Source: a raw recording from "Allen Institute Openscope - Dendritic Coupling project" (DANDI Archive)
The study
Awake head-fixed mice, free to run on a wheel, watch Gabor-patch sequences or natural movies while a dual-beam two-photon mesoscope images two depths of a visual cortical area at once. The project asks whether coupling between apical dendrites and cell bodies depends on how well visual input matches predictions.

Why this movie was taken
It is one of many recordings, not chosen for what it shows, and may be uneventful. Here movies play only in their habitual forward direction. Male mouse 644972 (Rbp4-Cre;Camk2a-tTA;Ai93, 155 days old), anteromedial visual area; GCaMP6f in layer 5 pyramidal neurons brightens as calcium rises with activity. Left: nominal depth 25 µm, aimed at apical dendrites. Right: 295 µm, aimed at cell bodies. Contrast is fixed but set separately per panel; bright cells can ghost at the same spot in the other panel. The clip is a 50.11 s excerpt, 160 frames, each averaging 3 raw frames taken at 9.5 Hz, motion-corrected and denoised by the authors. Scale not recorded. Movies: 'flower' 0.8-9.8, 20.8-29.8 and 40.8-49.8 s; 'worms' 10.8-19.8 s; 'Touch of Evil' 30.8-39.8 s; blank screen between. Mean running speed is 0 cm/s until 47.5 s, then 3.

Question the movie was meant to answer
Does calcium activity in either plane change over time, with the movies or blanks, or together across planes?

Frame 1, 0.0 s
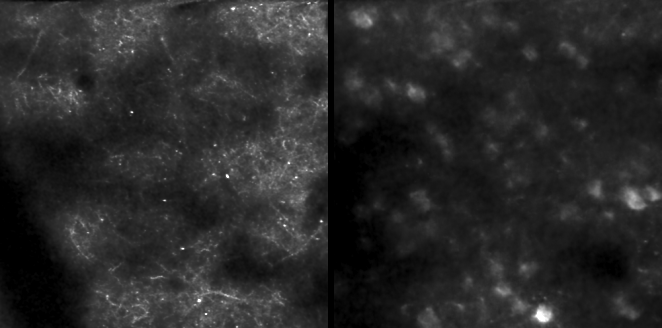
Layer 5 pyramidal neurons span the two planes: their cell bodies lie deep, and each normally sends an apical dendrite up to layer 1, where it branches into a tuft. In other work, sensory drive arrives largely on basal and perisomatic dendrites, while feedback and contextual input targets the tufts; tuft calcium spikes can promote bursting, and somatic spikes can travel back into the tuft. GCaMP6f reports the resulting calcium, rising quickly and decaying over hundreds of milliseconds. The experiment asks whether natural movies, and the blanks between them, engage the two compartments separately or together.

The mouse is now still, facing a blank screen just before the first 'flower' movie. In the shallow plane, tufts form patchy meshworks of thin processes, with a few longer branches and bright puncta that may be dendrites seen end-on. In the deep plane, scattered somata are mostly dim; a few are much brighter, and some show a darker centre, as expected when GCaMP stays out of the nucleus. The bright cells could be active or simply express more indicator, which one frame cannot settle. A dark flank shared by both depths is probably the shadow of a surface vessel.

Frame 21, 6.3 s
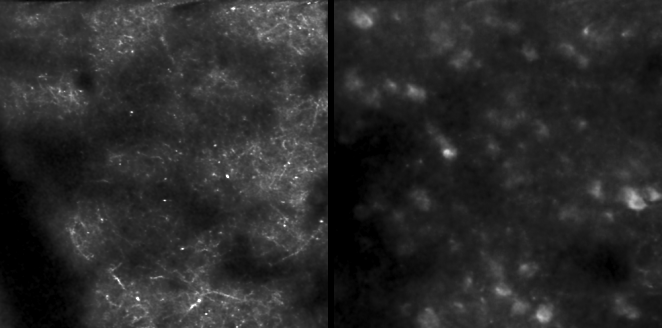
Individual layer 5 neurons fire in brief, staggered bouts around the start of the 'flower' movie, with no shared population response. The soma that was brightest at the start has dimmed by 0.9 s but stays above its neighbours, so it was active then and probably also has high resting fluorescence. Another soma is already climbing at 0.6 s, peaks at 0.9 s and has largely faded by 2.5 s; a ring-like soma beside two bright neighbours peaks at 3.5 s and is mostly settled by 4.1 s. One end of an elongated profile gives a small bout at 5.7 s, together with a distant dim soma, and is climbing again at 6.3 s. Such fading fits GCaMP6f decay after short spike bursts.

Apical dendrites are just as selective. One long branch lights up at 0.9 s, as does a short process beside, not over, the soma flaring then, so a ghost does not explain it. At 4.4 s a cluster of short tuft branches flashes for about one frame while no soma in the deep plane rises with it, and a few separate branches brighten at 6.3 s. These could be back-propagating spikes or local dendritic events; nothing here shows that coincident somata and branches belong to the same neurons. The 0.9 s flare began before the movie did, at 0.8 s, so the movie did not trigger it.

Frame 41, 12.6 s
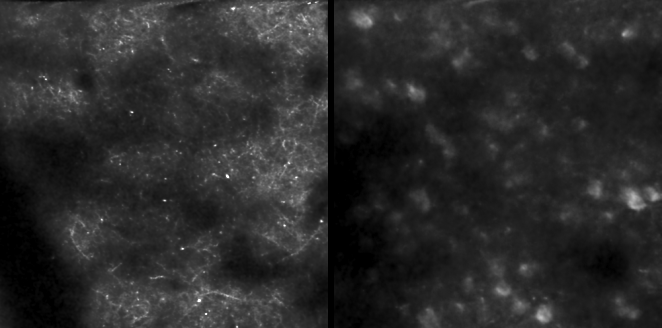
Layer 5 neurons keep firing in sparse, brief bouts, now carrying across the end of 'flower', the blank and the start of 'worms'. The end of the elongated profile peaks at 6.6 s, gives a smaller second rise near 7.9 s and is near baseline by 8.5 s; the tuft branches lit with it fade sooner, mostly by 7.2 s. The small outer soma of the bright group surges at 7.9 s. It is already fading when, at 8.2 to 8.5 s, a separate cluster of tuft branches flares in step with a small, thin deep structure, perhaps a dendrite. These sit at different lateral positions, so ghosting is unlikely, but a shared neuron is unproven.

During the blank, one soma flares from dim, peaking at 10.4 s, while the largest cell of the bright group climbs from 10.1 to 10.7 s and the soma that opened the clip rises slightly. Their steady glow is therefore at least partly high resting fluorescence, with real transients on top. This could be a response to movie offset or chance; later blanks can test it.

The soma that flared at 0.9 s then fires again, rising from 10.7 s, about when 'worms' begins, and peaking at 11.0 to 11.3 s. The short tuft process beside it lights up with it again, while the long branch of 0.9 s does not. The repeat makes one neuron plausible for the soma and the process.

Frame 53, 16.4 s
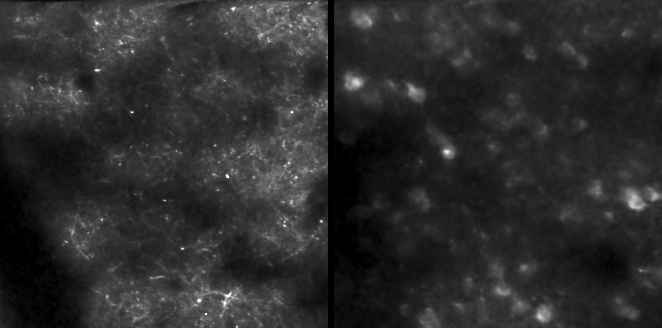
Layer 5 neurons now fire one after another during 'worms', with the mouse still. The soma that peaked at 11.0 s is near baseline by 13.9 s. In one neighbourhood, a steadily glowing soma flares at 14.5 to 14.8 s and has lost most of its extra signal by 15.8 s; the end of the elongated profile fires twice, peaking at 15.4 s, dipping at 16.1 s and rising again at 16.4 s; and a third soma flares only at 16.4 s. Their order does not sweep across the tissue, so separate inputs are likelier than a travelling wave. The rest of the profile barely changes, so it may belong to another cell. Elsewhere, a thin, dendrite-like structure flashes at 15.4 to 15.8 s and fades.

At 16.4 s one tuft lights up abruptly, with several branches radiating from a bright centre, probably a dendritic branch point, while neighbouring tufts stay steady. No soma beneath it brightens. In other work nearly all tuft events also appear in the soma (PMC6974354), so its soma probably lies outside the imaged plane, although a local dendritic event is possible. Branches in the same neighbourhood also flashed without a soma at 4.4 s. Two puncta much nearer the third soma brighten in the same frame, so they are better candidates for its dendrites. Movie content could drive these bouts, but 'worms' plays only once here.

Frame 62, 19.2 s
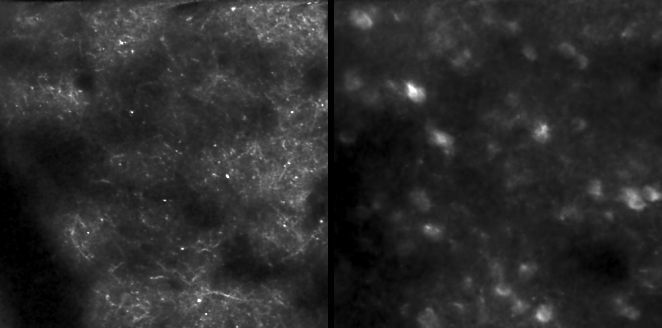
After a lull, several layer 5 neurons become active close together late in 'worms', while the mouse remains still. The two somata active at 16.4 s first peak at 16.7 s, and one of them does so with several short tuft branches and puncta scattered near it; those branches are dim by 17.3 s. One neuron with a wide tuft, or cells sharing input, would fit. The radiating tuft flash is nearly gone by 17.0 s and the somata are near baseline by 17.6 s. At 18.3 s a soma beside the dark flank flares and is nearly dark by 18.9 s, suggesting a short spike burst. At 18.6 s the middle of the elongated profile, the outer cell of the bright group and a distant soma are up; two more somata follow at 18.9 s, and the steadily glowing neighbour fires again at 19.2 s. Most cells stay unchanged, so a shared movie feature or common input could have recruited this subset, but chance remains possible. Blank onset cannot be the cause, as 'worms' is still playing.

The profile's middle brightens without the adjoining end, supporting a separate cell, perhaps an elongated cell body.

In the tuft plane, puncta flash in one patch at 18.3 s and in another from 18.9 s. Timing overlaps with the somata but positions do not match, so ghosting is unlikely and coupling unproven.

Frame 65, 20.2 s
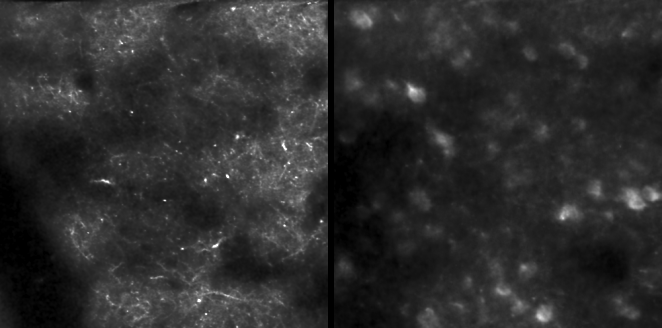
Layer 5 activity changes hands as 'worms' gives way to the blank at 19.8 s: the late-movie somata quieten, and tuft branches and one other soma take over. Two of the late-movie somata fade steadily and are close to baseline by 19.9 s, as expected for GCaMP6f decay once spiking slows. The brightest soma peaks at 19.5 s and has lost roughly half of its extra signal by 20.2 s, so it too has probably stopped bursting strongly.

One short apical branch lights up at 19.9 s, too close to movie offset to call it evoked, and stays bright. By 20.2 s, several separate branches and puncta elsewhere flare, while a previously dim soma brightens abruptly. They sit at different lateral positions, which argues against ghosting. The scattered branches could belong to one wide tuft driven by back-propagating spikes, or to several neurons sharing input.

A soma also flared soon after the previous offset, but without this tuft activation. An offset response is therefore possible, though chance is not excluded.

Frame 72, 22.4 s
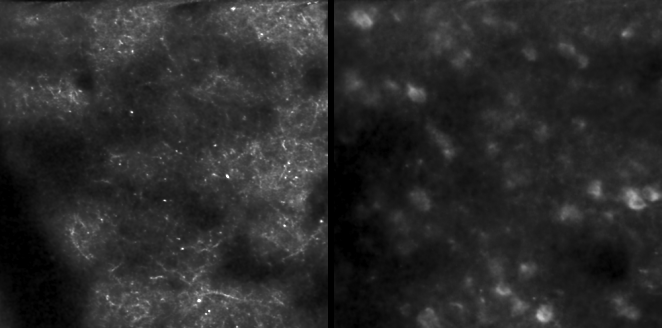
The scattered tuft branches and the soma that lit up together at 20.2 s peak almost together, around 20.5 s, during the blank. The branches dim first and are mostly silent by 21.4 s, while the soma stays bright through 20.8 s and nears baseline by 22.4 s. This fits one neuron with back-propagating spikes, or two populations sharing input, but identity remains unproven; in other work calcium signals decay more slowly in somata than in dendrites (PMC6974354). The short branch from 19.9 s fades earlier, so it probably had a separate source. All of this began before 'flower' returned at 20.8 s, so the movie did not trigger it.

The small distant soma that fired at 0.9 and 11.0 s fires again, rising from 20.5 s and peaking near movie onset, this time without its adjacent tuft process. Its activity has now fallen around three successive movie onsets, but twice it began before the onset, so the movie itself cannot be the trigger. After onset, a different subset becomes active by 21.4 s: a steadily glowing soma, two tuft branches and one end of the elongated profile. They subside by 22.1–22.4 s, leaving a lull. That end brightens after the profile's middle has dimmed, so the profile may comprise two overlapping structures rather than one elongated cell body.

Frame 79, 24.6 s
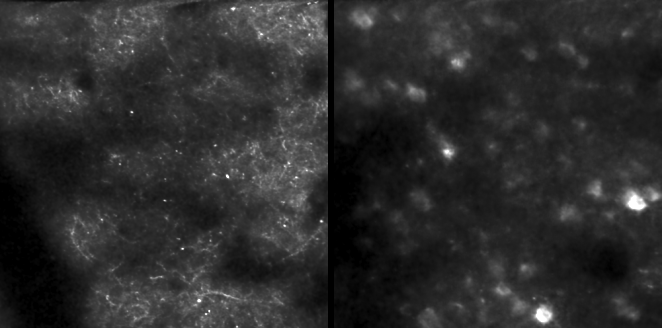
The lull among layer 5 neurons ends midway through the second 'flower' showing, when at least four separated somata become active within about 0.6 s while the mouse stays still. One end of the elongated profile rises first, at 24.0 s, and is bright by 24.3 s. A soma that had been dim begins to rise at 24.3 s. By 24.6 s, the ring-like cell of the bright group and a distant, steadily glowing soma have jumped, suggesting abrupt spike bursts in both. The group's cell loses its dark centre probably through display saturation, since its immediate neighbours barely change. The profile's end again lights up without the rest, supporting two overlapping structures.

The tuft plane shows no matching activation, so somatic firing here is not accompanied by clear calcium entry in the imaged tufts, although these cells' tufts may lie elsewhere. In V1, about 40% of layer 5 somatic events fade before reaching the distal tuft, probably those with low-frequency spikes (PMC6974354). A shared movie feature could recruit the group. Two of the four, the profile's end and the dim soma, also rose together in the first 'flower', but at 5.7 s, about a second later in the movie, and the other two stayed quiet then, so a reliable movie response is unsupported.

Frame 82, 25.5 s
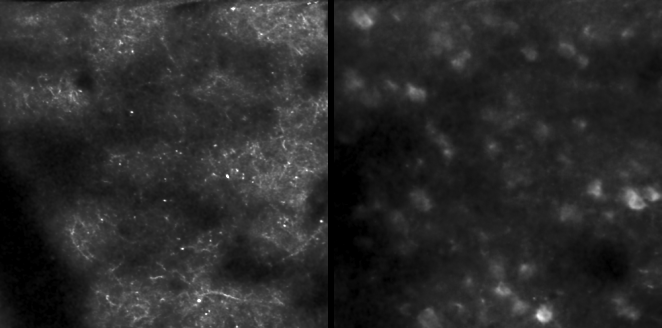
The four somata that became active around 24.6 s now quieten together while 'flower' continues, so their firing was a short episode, not a sustained response to the movie. The end of the elongated profile has lost most of its extra signal by 24.9 s and is near baseline by 25.2 s. The soma that had been dim fades over the same period, and the other two settle towards their usual glow. With no clear second rise in any of them, this fits GCaMP6f decay after brief spike bursts. A fifth soma, at the edge of the bright group, joins last: it peaks at 24.9 s and is mostly settled by 25.5 s. The group's ring-like cell shows its darker centre again by 24.9 s, supporting display saturation at the peak, with indicator still excluded from the nucleus.

The tufts stay largely steady, except for a few small puncta that brighten beside an already bright one by 25.5 s. These are probably cross-sectioned dendrites with local calcium entry. They appear as the somata are already dimming, so these data give no evidence of coupling between the two.

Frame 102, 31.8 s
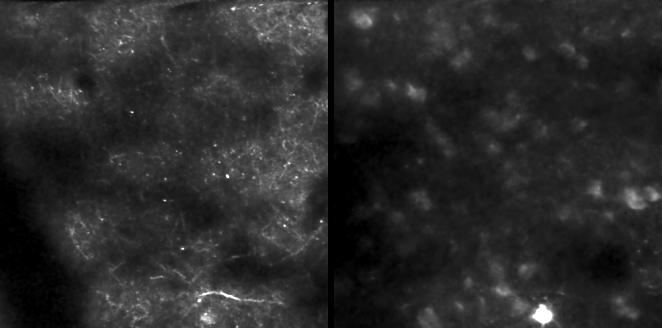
One layer 5 neuron now fires strongly, and for the first time its soma and a nearby long apical branch surge together. Both climb to a peak at 27.7 s during 'flower'. The branch then drops within a frame, gives a small second rise at 29.0 s and is near rest by 29.6 s, while the soma stays raised until about 30.3 s. Both jump at 31.2 s, about 0.4 s into 'Touch of Evil', peak at 31.5 s with several further branches lit around them, and are already easing at 31.8 s. The long branch runs close to, but not over, the soma, so a ghost cannot explain its signal, and repeated pairing makes a shared neuron plausible. This same soma jumped about as strongly at 24.6 s without the branch, so somatic firing does not always reach it. Back-propagating spikes or a tuft calcium spike promoting bursting could drive the branch, and each joint rise falls within a frame or two, so neither compartment can be shown to lead. The round glow directly above the soma, and the faint line below the branch, are probably ghosts of each.

The new movie may have contributed, but this pair was also active during 'flower'. A smaller soma touching the paired one flares separately at 29.9 s. Elsewhere, a tuft patch with bright puncta flares at 29.3 s, before 'flower' ends, in step with the small, thin deep structure that accompanied it at 8.5 s. This is a second recurrent pairing across planes.

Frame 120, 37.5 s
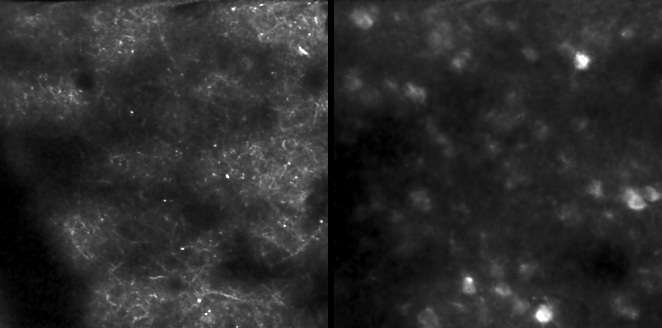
A second layer 5 neuron, whose small soma touches the paired one, now bursts twice during 'Touch of Evil', and a different set of tuft branches fires with it each time. This neighbour and a short process ending in a bright spot beside it peak at 33.1 s and again at 34.4 to 34.7 s. Four separated tuft branches light up at 33.1 s, fade by 33.7 s and light up again at 34.4 s, far enough to the side to exclude ghosts. One neuron with a wide tuft is plausible, though shared input is not excluded. When the same soma flared more weakly at 29.9 s these branches stayed dark, which fits calcium entering the distal tuft mainly with stronger bursts.

The original pair separates meanwhile. The long branch is close to rest by 32.8 s while its candidate soma is still bright, and the soma then declines. It rises again at 37.5 s without a comparable branch surge. In slices, distal dendrites gave reliable calcium signals only once somatic spiking exceeded about 50 Hz (PMC6974354), so slower firing could explain this.

Other neurons take brief turns: the largest cell of the bright group at 32.5 s, and at 35.6 s the distant soma that earlier fired around three movie onsets, now in mid-movie. At 37.5 s two somata and a short, thick branch flare together at different lateral positions. This favours sparse, cell-specific drive over a sustained population response.

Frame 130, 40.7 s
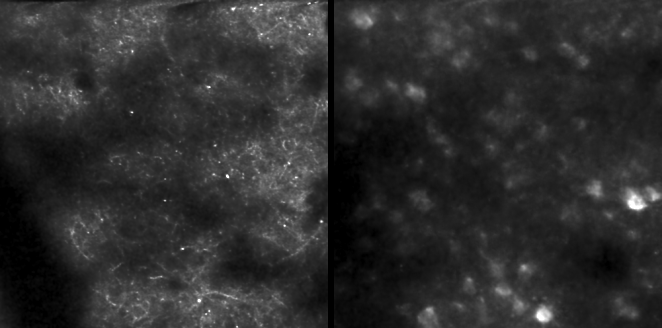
The layer 5 neurons active at 37.5 s fall quiet through the end of 'Touch of Evil', then one cell of the bright group fires abruptly in the blank. The short, thick branch is nearly dark by 38.1 s, whereas the two somata that flared with it fade over about 1.5 s, one of them with a small second rise at 39.4 s. Thin dendrites generally clear calcium faster because of their high surface-to-volume ratio, so this does not rule out a shared neuron. The soma of the long-branch pair peaks at 37.8 s and declines slowly, with the branch still at resting glow.

At 40.0 s, just after movie offset, no new response appears in either plane. By 40.7 s the largest cell of the bright group has jumped, before 'flower' starts. It also rose in the first blank, but it flared during movies too, and no comparable rise was noted in the two intervening blanks, so a consistent offset response is unlikely. A few tuft puncta brighten at the same time, at a different lateral position; this could be coincidence.

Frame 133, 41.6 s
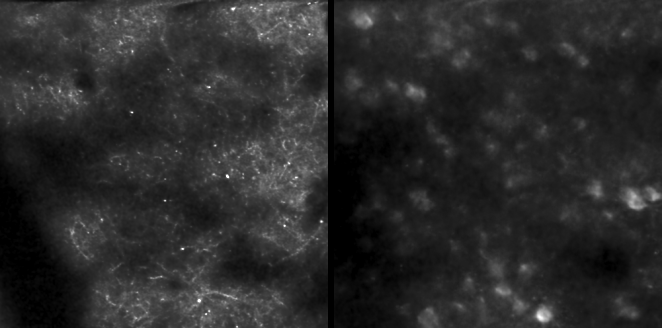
The bright group's neuron stops firing strongly, and the third 'flower' showing, which began at 40.8 s, recruits no clear replacement among the layer 5 neurons. Its extra signal falls sharply by 41.0 s and is mostly gone by 41.3 s, with little further change by 41.6 s. This single smooth decline fits GCaMP6f decay after a short spike burst, which began in the blank and was not prolonged by the movie. The surge was concentrated in a ring-like lower part while the adjoining upper part changed much less, so what I called the group's largest cell may be two overlapping somata.

One other soma in the deep plane dims gradually, while most keep their resting glow. The tufts also stay largely steady. In the second 'flower', a subset of somata and branches was active about 0.6 s after onset; its absence here weakens the case for a reliable onset response, although sparse neurons can skip trials.

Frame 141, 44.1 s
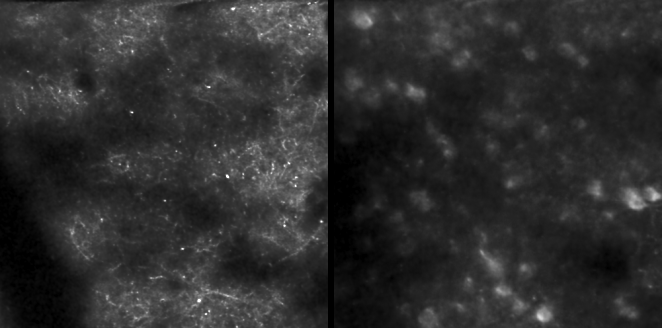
Layer 5 neurons become active one by one about 2 to 3 s into the third 'flower', with the mouse still still and no shared population response. A steadily glowing soma brightens modestly at 42.5 to 42.9 s and is close to its resting level by 43.8 s. The small, thin deep structure that fired at 8.5 and 29.3 s flashes again at 43.2 s, and the same tuft patch flares with it a third time. Their lateral positions differ, so a ghost is unlikely, and the repeats make one neuron plausible, with the deep structure perhaps its dendrite. They come 2.4 s into this showing but over 7 s into the earlier ones, so the movie does not set their timing.

Another soma starts rising at 43.2 s, peaks at 43.5 s and is mostly faded by 44.1 s. An elongated profile with a thin, tapering process instead climbs gradually to 44.1 s. It is probably a soma and its proximal dendrite, filled by calcium from continued spiking. It is not the elongated profile of the earlier showings, which lies elsewhere and stays quiet here. In the tuft plane, a separate patch is also brighter from 43.8 s; its coupling to the active somata is unproven.

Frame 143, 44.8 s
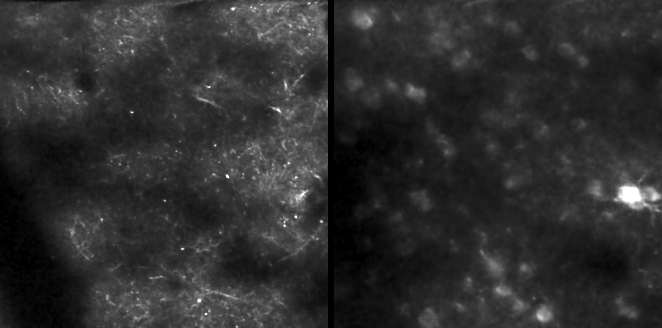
One layer 5 neuron of the bright group fires a very strong burst about 4 s into the third 'flower', and several tuft branches light up with it. Its soma brightens by 44.4 s and surges by 44.8 s, with thin proximal dendrites now standing out around it, probably because the burst has carried calcium into them. The ring-like cell below brightens far less, supporting two overlapping somata.

The tuft branches are already most of the way up at 44.4 s, and peak with the soma at 44.8 s. Dendritic signals rise faster than somatic ones in other work (PMC6974354), so this need not mean that the tuft led. Back-propagating spikes or a tuft calcium spike promoting the burst could produce it. Branches far from the soma's lateral position cannot be ghosts, though the patch directly above it may partly be one. A single wide tuft is plausible but unproven.

The cell that jumped 3.8 s into the second 'flower', without clear tuft activation, was the ring-like neighbour and not this one, which stayed quiet then. The two events therefore give no evidence of movie-locked drive. The elongated profile peaks at 44.4 s and then fades.

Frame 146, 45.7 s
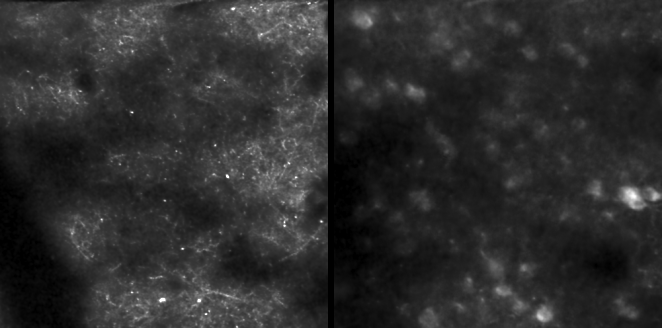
The bright group's neuron stops bursting strongly, and calcium falls first in the tuft, then in the proximal dendrites and last in the soma. Most of the tuft branches lit at 44.8 s are back near resting glow by 45.1 s, including those too far from the soma to be ghosts. The thin processes around the soma are weaker at 45.1 s and barely visible by 45.4 s, while the soma itself, its display saturated at first, declines steadily and is still raised at 45.7 s. If these branches belong to this cell, their high surface-to-volume ratio could explain the order; it need not mean that the tuft spiked separately, and shared identity remains unproven. As the upper soma dims, the ring-like cell below it stands out again, further supporting two overlapping somata.

No other soma takes over during 'flower', and the elongated profile keeps fading. At 45.7 s one tuft punctum flares abruptly, probably a dendrite in cross-section. No soma beneath it brightens, so a ghost is unlikely.

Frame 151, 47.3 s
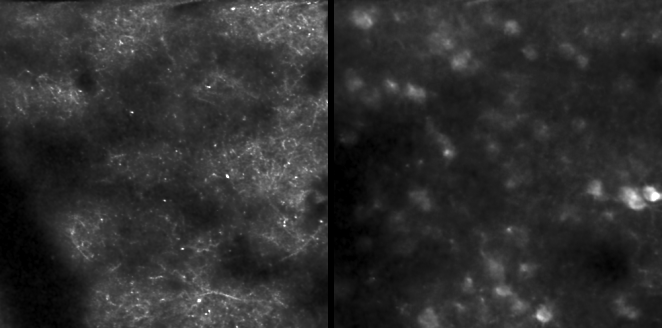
Several layer 5 neurons fire in overlapping bouts about 5.5 to 6.5 s into the third 'flower', while the mouse is still stationary. One end of the elongated profile active in the earlier showings jumps at 46.3 s, peaks at 46.6 s and is largely faded by 47.3 s, with little rise in the rest, again favouring two overlapping structures. A second soma peaks at 46.6 s, and a third rises until about 47.0 s. By 47.3 s the small outer cell of the bright group has surged, while its large neighbour stays down. The profile's end also peaked 5.8 s into the first 'flower', and the second soma fired close to it in all three showings, but in the second both came about 2 s earlier. Shared input to these two cells is therefore more plausible than fixed movie timing, though weak locking is not excluded.

In the tufts, the punctum from 45.7 s peaks at 46.0 s and is near rest by 46.6 s. The long branch and its candidate soma both stay close to rest. Running is recorded only from 47.5 s; rising arousal beforehand could recruit these cells, but that is a guess.

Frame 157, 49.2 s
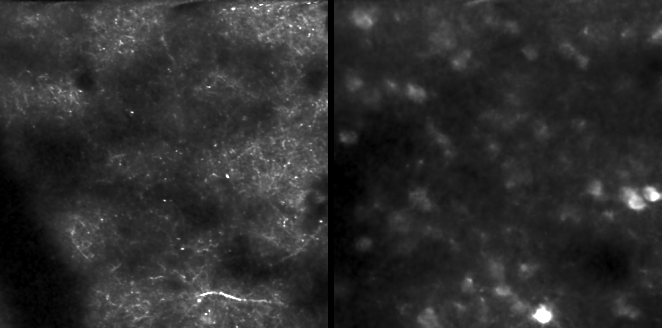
The soma and long apical branch paired at 27.7 and 31.5 s surge together again, restoring the case for one neuron. The soma begins climbing first, from 48.2 s, while the branch stays near rest until 48.8 s; both then jump by 49.2 s, late in 'flower'. The branch, beside rather than over the soma, cannot be its ghost. Firing that built up before a strong burst back-propagated into the branch would fit this order, but a dendritic calcium spike could still have promoted the final surge, which both show within one frame.

Before this, the outer cell of the bright group peaks at 47.9 s and eases from about 48.5 s. It had also surged about 7 s into the first 'flower', but not in the second. Several separated somata join from 47.9 s: one is mostly gone by 48.5 s, two others peak near 48.2 s and fade. Tuft branches and puncta and a small deep structure at a different lateral position flare at 48.2–48.5 s. About six deep structures are then raised at once, more than at any earlier moment, in the 2.5 s in which running is first recorded. Running-related arousal could recruit them, since locomotion raised layer 5 activity in V1 without changing soma–tuft coupling (PMC6974354), but most cells stay steady and this is one running onset.

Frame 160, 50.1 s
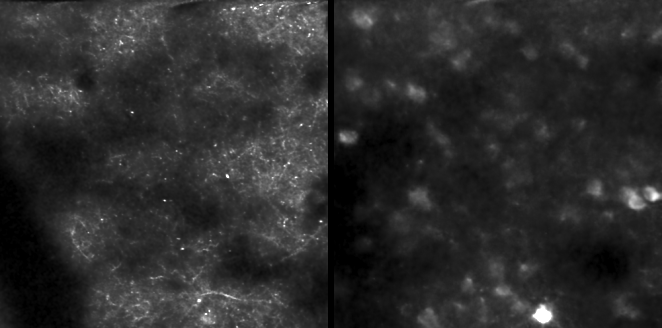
The paired soma and branch separate again as their burst ends: the long apical branch loses a little calcium signal by 49.5 s, much more by 49.8 s and is near resting glow by 50.1 s, while the soma stays bright. As after 31.5 s, this fits one neuron whose thin dendrite clears calcium faster, or whose later, weaker spikes no longer drive much calcium into the branch. The soma's display is saturated, so its own decline could be hidden.

The soma beside the dark flank, which had peaked at 48.2 s and partly faded, fires a second time at 49.8 to 50.1 s, and a distant one rises modestly. This coincides with movie offset, but the first soma was already in an active spell, so an offset response is doubtful; the mouse is now running. No matching tuft activation appears.

Over the excerpt, both planes change through sparse, staggered bouts without consistent locking to movies or blanks. Cross-plane coincidence recurs in several candidate neurons, each with its own branches, and somata also fire without them. Neither shared identity nor the leading compartment is established.

